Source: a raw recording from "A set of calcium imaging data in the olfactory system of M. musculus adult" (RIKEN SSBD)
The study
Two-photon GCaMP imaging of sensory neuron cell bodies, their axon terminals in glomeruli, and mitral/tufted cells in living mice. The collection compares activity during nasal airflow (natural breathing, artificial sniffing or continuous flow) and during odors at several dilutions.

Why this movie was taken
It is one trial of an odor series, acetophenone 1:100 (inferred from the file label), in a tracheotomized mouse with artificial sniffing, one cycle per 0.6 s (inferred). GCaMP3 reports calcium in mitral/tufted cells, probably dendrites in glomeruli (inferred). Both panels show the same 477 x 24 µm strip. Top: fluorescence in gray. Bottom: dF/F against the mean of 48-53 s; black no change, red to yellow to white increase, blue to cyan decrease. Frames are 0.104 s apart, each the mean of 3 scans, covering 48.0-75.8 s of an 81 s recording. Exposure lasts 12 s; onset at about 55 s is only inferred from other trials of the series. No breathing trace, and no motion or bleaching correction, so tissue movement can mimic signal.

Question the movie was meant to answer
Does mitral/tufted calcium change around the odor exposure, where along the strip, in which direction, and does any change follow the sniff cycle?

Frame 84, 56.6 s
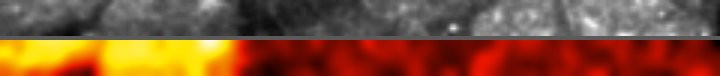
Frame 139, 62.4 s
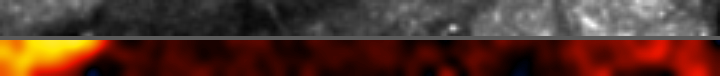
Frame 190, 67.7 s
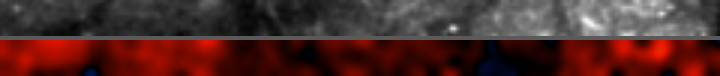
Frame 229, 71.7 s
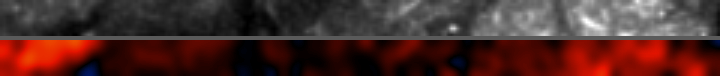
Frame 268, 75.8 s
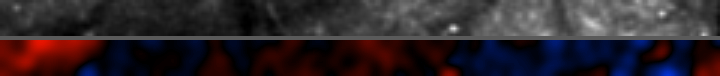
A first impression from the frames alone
Output dendrites miss one sniff response at the inferred odor end, then restart abruptly. Seen: after a peak at 67.0-67.1 s, calcium falls through 67.7-67.8 s to about 5% above baseline at 68.1 s, then jumps to about 47% by 68.3 s. The kymograph shows a single dark break in an otherwise regular train of bursts. The brightest territory keeps cycling, so airflow did not stop. The notes report the same timing in all four trials. Inference: a passive washout should decline over sniffs rather than vanish and return. Candidates are a brief clean-air gap before residual vapour arrives, a burst of inhibition at odor end, or receptor neurons blocked by the falling concentration and then released. The restart comes slightly more than two cycles after the last full peak, so its phase may also be shifted.

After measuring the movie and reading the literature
Nerve cells skip one sniff when odor ends
At about the moment a 12-second smell should have ended, one cluster of smell-relay nerve endings in the mouse brain skipped exactly one sniff and then started again, in all four recordings, but nobody measured the odor, so a brief gap in its delivery may be the whole cause.

The tests that decide cause are missing: no odor trace, blank valve, other duration, dilution or odor accompanies these four trials. What follows is a firm observation with an untested mechanism, in one glomerulus and one field of view.

Mitral/tufted calcium in a glomerulus at the dim end (A) pulses with each artificial sniff through a 12 s acetophenone exposure. At the inferred odor end it skips one pulse. In the main movie it falls from +202% near 67.1 s to +10% at 68.07 s, then reaches +132% by 68.4 s. In 4 of 4 trials the first sniff window after onset + 12 s contains no rise, while all 48 preceding windows rise by 84-130 points and all 36 following windows by 64-141. Onset to minimum is 12.58 s in each trial. Restart peaks average 139, 183 and 201% over three sniffs.

Sniffing continued, because the bright regions still peak in the missed cycle. Motion, saturation and repeated frames do not explain the loss, and a one-pixel shift changes A by at most 4 points. Three-scan averaging and the dF/F baseline cannot remove one cycle from one glomerulus only. A phase shift specific to A is not shown.

Other territories give mixed evidence. Bright region E dips below its eight preceding cycles in 4 of 4 trials, as general loss of odor drive would predict. Neighbour B does not fall in any trial. Its averaged rise from 37 to 61% is clear in only 2 of 4 trials; the main movie just reaches the earlier maximum and trial 13 stays within range. C rises clearly in 3 of 4. Some departures begin about 0.1 s before onset + 12 s, and C may include out-of-focus signal.

Simple smooth washout is ruled out. I favour a one-sniff clean-air gap at valve closure followed by residual vapour (about 50%). A neural offset event acting on lingering odor is next (about 30%): it would explain why B and C do not fall, but A's decay shows no active suppression. A concentration or pressure transient is about 15%.

The record has no paper text and the likely source, Iwata et al. 2017, was not retrieved, so it may plot this. The nearest paper opened, PMC3578271, reports OFF responses in juxtaglomerular cells and about 2% of glomerular regions. One omitted sniff followed by restart was not found in ten searches of titles and abstracts.

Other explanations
1. Neural offset event with lingering odor (about 30%): inhibition of A, or hyperpolarisation and recovery of its receptor neurons, at odor end. For: B or C does not fall with A, and rises in some trials; restart grows over three sniffs; E dips in 4 of 4. Against: B's rise is clear in only 2 of 4, so an OFF burst in B cannot be the general cause; no extra active drop is seen in A; lingering odor is still required.
2. Transient concentration or pressure increase at valve closure, blocking A's receptor neurons and recruiting B or C (about 15%). For: opposite signs from one cause. Against: at odor onset A grows from 332 to 361 rather than blocking; D/E peaks stay regular.
3. Sniff pump stops or skips (about 2%): rejected by continued D/E peaks in 4 of 4.
4. Motion, focus, bleaching, splice or processing (about 1%): rejected by checks. 
5. Other or unknown: about 2%. Simple smooth washout is inconsistent with zero response followed by 119-141 point rises in the next sniff.

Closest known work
PMC3578271 (passages read), the nearest: juxtaglomerular neurons and about 2% of responding glomerular regions in mouse show calcium OFF responses that follow odor end when duration is changed. Same: a response timed to odor end. Different: no single-sniff omission and restart in an excited output glomerulus in the passages read. That omission and restart is what is left as new, if delivery is excluded.
PMC3610170 (passages read): mitral/tufted GCaMP2 glomerular imaging; apparent offset responses in awake mice can come from sniff bursts. Here sniffing is artificial and regular.
PMC6597857 (passages read): artificial inhalation, sparse inhalation-linked suppression; no matching offset pause.
PMC7335155 (passages read): receptor-neuron antagonism in mixtures, odor panel with acetophenone and photoionisation measurements; no matching offset text.
PMC7073388 (passage read): paired glomeruli decay similarly after odor end; no pause and restart in that passage.
PMC11908152 (opened): the search words returned only a reference-list passage.
PMC13116878 (passages read): basal activity map; useful only for the Iwata citation.

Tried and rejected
- Uniform OFF burst in B: my first reading from the four-trial average; a per-trial test narrowed it to 2 of 4 clear.
- Global sniff skip or pump stop: rejected.
- A-specific phase reset: not shown, below frame resolution. A pre/post clock comparison was discarded because a small period error accumulates.
- Motion, duplicate frames, saturation: rejected. My first draft gave the shift as under 0.25 um; the corrected bound is about 0.5 um.
- Faster-than-passive decay in A as proof of inhibition: not shown.
- Raw-data processing: each frame averages 3 scans (0.104 s), which blurs but cannot delete a 0.6 s cycle in one glomerulus while others keep theirs; dF/F uses one fixed baseline and the gap is in the gray panel; the excerpt continues to 75.8 s, well past the gap. Lack of offset subtraction can alter percentages, not the zero rise.
- Specificity to odor, dilution or a blank valve: not testable.
- Literature searches on depolarisation block and olfactometer transients: nothing matching in titles and openings.

